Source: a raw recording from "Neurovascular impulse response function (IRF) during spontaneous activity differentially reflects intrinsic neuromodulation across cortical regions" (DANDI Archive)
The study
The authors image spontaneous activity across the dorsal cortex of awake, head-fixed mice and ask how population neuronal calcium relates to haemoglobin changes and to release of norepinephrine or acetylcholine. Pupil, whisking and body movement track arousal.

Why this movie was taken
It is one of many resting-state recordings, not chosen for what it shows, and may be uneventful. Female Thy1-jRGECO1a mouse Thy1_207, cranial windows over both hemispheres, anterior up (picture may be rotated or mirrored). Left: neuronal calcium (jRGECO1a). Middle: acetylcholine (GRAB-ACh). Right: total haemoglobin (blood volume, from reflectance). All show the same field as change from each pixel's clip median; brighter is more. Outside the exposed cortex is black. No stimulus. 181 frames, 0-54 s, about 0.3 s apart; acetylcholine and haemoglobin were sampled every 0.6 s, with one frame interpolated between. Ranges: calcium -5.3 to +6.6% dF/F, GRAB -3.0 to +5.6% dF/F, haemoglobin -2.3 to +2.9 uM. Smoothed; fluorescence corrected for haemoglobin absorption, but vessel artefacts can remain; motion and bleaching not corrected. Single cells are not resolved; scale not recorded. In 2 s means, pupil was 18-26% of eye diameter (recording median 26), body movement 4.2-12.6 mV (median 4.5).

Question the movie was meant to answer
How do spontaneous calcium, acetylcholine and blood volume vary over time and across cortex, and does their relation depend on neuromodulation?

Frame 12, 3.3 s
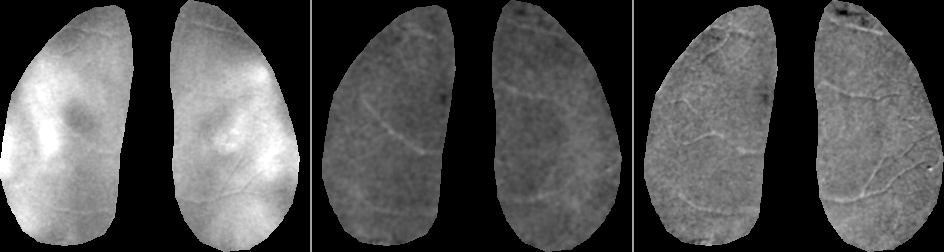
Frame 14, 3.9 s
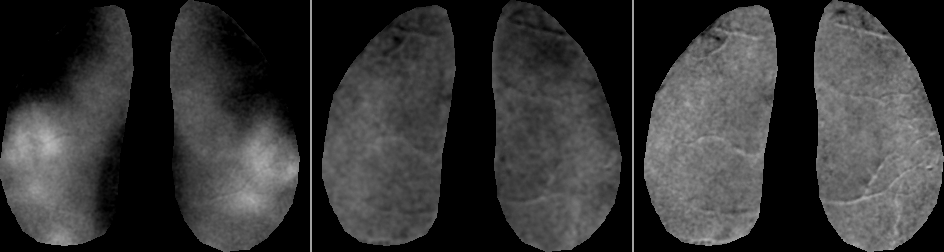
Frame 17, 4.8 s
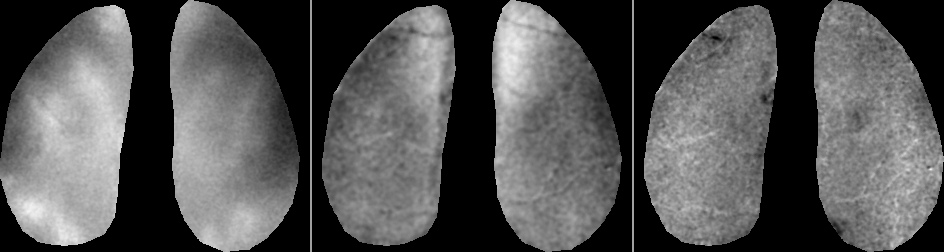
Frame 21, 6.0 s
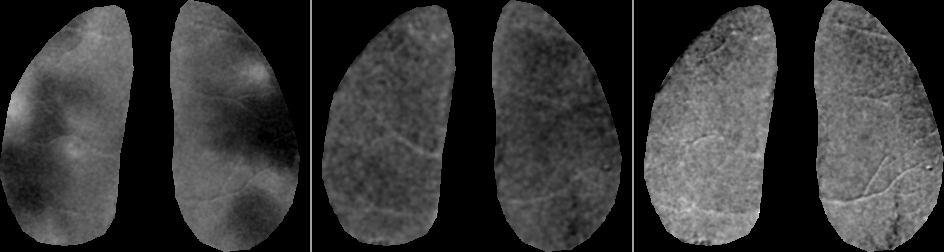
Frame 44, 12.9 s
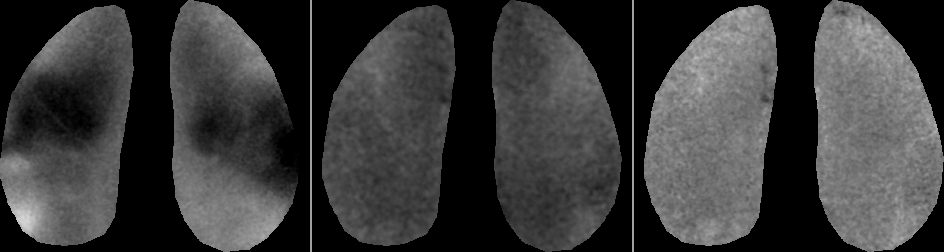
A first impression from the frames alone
One small vessel may empty after a local neuronal pause as well as fill after local firing. Frames: this vessel is bright in haemoglobin at 16.5-16.8 s, after the calcium focus beneath it at 15.6 s. At the same place a faint dark mark seems to appear at 4.5-4.8 s and again at 41.4-43.2 s. Those times follow the round calcium troughs centred there at 3.0 s and 39.3 s by roughly 1.5-2 s. The notes describe only the filling. Established: arteriole dilation lags excitation, and local blood volume can fall when activity falls. Inference: the vessel follows pauses as well as bursts, which would be a spontaneous negative vascular response at the scale of one vessel. The dark mark is weak, and the troughs at 12.9 and 33.9 s have no obvious dark partner in the sheets, so this is a candidate only.

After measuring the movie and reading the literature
A small brain vessel follows local activity both ways
In one 54-second recording from a resting mouse, the blood content of one small surface vessel, compared with the tissue around it, tended to rise about a second after nearby nerve cells became more active than their neighbours and to fall about a second after they became less active, as ordinary blood-flow control would predict.

Small arteries on the brain surface normally fill after nearby neurons become active. The first reader asked whether one such vessel also empties after a pause. Two tests that would settle it could not be run, vessel diameter and registration of the raw images, and the one available repeat, a second run of the same mouse, did not confirm it: the vessel there is predicted as well by distant cortex as by its own patch, and dips after pauses are at chance (8 of 11).

In this movie the observation is real. The vessel rises 0.96 uM above its surround at 16.8 s. A dark mark lies on the same pixels at 4.2-4.8 s, weakly at 42.6-43.2 s, and at times the reader did not list, including 1.2 and 40.2 s. It is single-sided, unlike movement edges. At 42-43 s it is only relative: the surrounding tissue brightens slightly.

Over the whole clip, calcium beneath the vessel, relative to nearby cortex, leads it by about 1.2 s (r 0.56, chance limit 0.25), and 0.50 without the bright event. The calcium that best predicts the vessel lies under it, and discs beyond 30 px do worse. Of 16 pauses, 9 were followed by a dip over 0.1 uM (chance 5.5, none of 79 shifts) and 12 by a value lower than just before (p 0.013), but the plain below-median count, 11 of 16, is not significant (p 0.09). Of 14 bursts, 11 were followed by a rise. In one model pauses and bursts have nearly equal slopes, and earlier bursts do not explain the dips. Changing disc or annulus size keeps the relation in 12 of 12 variants.

Against it: five pauses fail, including 12.9 s; some dips have no preceding pause; a longer averaging window loses the pause effect (p 0.28); removing shared fine-scale modes halves the dip. Zero is a clip median, so emptying below resting tone is untested, as are constriction and cause.

The tissue-wide relation is common. In all six movies, five mice, local haemoglobin falls after low calcium at 1455 of 1765 sites and rises after high calcium at 1515, where shifted data give at most 57% falls. This site is middling (169th of 345).

The nearest paper opened finds spontaneous blood volume to be a linear, smoothed copy of local firing (PMC9235295); another shows that suppressing activity narrows arterioles (PMC7556878). The dataset's abstract builds on such a response function; its full paper was not available. What remains is one vessel in one clip that follows pauses as well as bursts. A distinct negative vascular response is not shown.

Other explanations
1. Motion or large-vessel artefact (about 7%). For: no motion correction. Against: mark is single-sided and on the vessel; after regressing out six outside fine-scale modes r falls 0.63 to 0.53 (null -0.27 to 0.19) and the negative slope stays (0.205, p 0.019), though the low-calcium dip halves to -0.11.
2. Post-dilation undershoot or vasomotion unrelated to pauses (about 20% as contributor to single dips). For: dips at 33.6, 36.6 and 48.0 s lack low preceding calcium; pial vasomotion exists (established). Against: earlier-burst terms are small and positive (0.08, 0.05).
3. Global haemoglobin swings with larger gain in the vessel (about 10%). For: ring and global explain 86% of raw vessel variance; in the second run removing them weakens the dip to p 0.08 and distant discs predict the vessel as well as its own (95th percentile 0.50, own 0.50). Against, in the main clip: residual still r 0.55 at 1.2 s.
4. Haemoglobin absorption leaking into calcium (under 5%). Against: it should be near zero lag; the peak is at 1.2 s.
5. Acetylcholine as driver (about 5%). For: sensor correlates with dv, 0.52 at 0.3 s. Against: calcium partial r given acetylcholine 0.56. Norepinephrine was not recorded here: untested.
6. A special pause-triggered constriction (about 5%). Against: slopes match in both directions.
Percentages are judgements; contributors may overlap.

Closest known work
Nearest: PMC9235295 (opened by passages): spontaneous blood volume in awake mice is a delayed, smoothed, linear copy of local firing. Same: spontaneous, local, linear, so falls are implied. Differs: ultrasound, no single surface vessel in the passages read, pauses not separated there. What is left as new is one example at one surface vessel, with the pause side measured.
PMC7556878 (opened by passages): two-photon in awake mice; lowering activity with muscimol shrinks basal arteriole diameter, pial more than penetrating; a figure title states neural activity bidirectionally controls it. Differs: drug or chemogenetic change, not second-long spontaneous pauses.
PMC4922613 (opened by passages): separates local from global haemodynamics in awake visual cortex. Differs: visual stimulation.
PMC7758068 (opened by passages): arteriole dilation and constriction across sleep and wake. Differs: no local calcium map.
PMC11002944 (opened by passages): oxyhaemoglobin stays elevated during evoked neural depression; a counter-example.
PMC2706044, PMC5206542 and PMC5911040 (ids tried from memory) were not in the open collection. Recalled leads, untested: Devor 2007, Ma 2016, Mateo 2017.

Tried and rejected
- Second run as a replicate: r 0.48-0.50, but far discs reach 0.62 and event counts are at chance for troughs (8 of 11) and bursts (9 of 16), so not counted as a repeat. Relocation match was only 0.57, so misplacement is possible.
- Kernel 0.6-2.1 s: negative slope 0.179, p 0.28. Replaced by 0.6-1.2 s after seeing the lag curve; a search over all windows then gave none of 79 shifts as deep.
- Event averages at 0.9-2.1 s with other calcium definitions: absolute troughs weaker (-0.093, p 0.02, n 11); calcium with global mean regressed out, no trough effect (p 0.24, n 20); bursts null for both (p 0.53, 0.20). My first report said the effect depends on referencing calcium to nearby cortex; at 0.6-1.2 s the unreferenced discs also give r 0.44-0.54, so that was too strong.
- A fixed 1.5-2 s lag: not supported; best 1.2 s, and r is near 0 at 1.5 s without the event.
- Rank of this site: r 0.33, 169th of 345; the vessel is not special.
- Could the processing make it? Clip-median subtraction sets an arbitrary zero, so "emptying" is relative. Ring subtraction makes the 41-43 s dip partly a bright surround, but does not make the relation, since the vessel alone also falls. Interpolated frames were left out of the tests. Smoothing spreads the vessel but adds no lag. The 54 s excerpt was not chosen for this, though the vessel was. Choosing the mask from its brightest event favours bursts, not dips. Motion is only partly excluded.
- Pupil and body movement not modelled: 2 s bins too coarse.

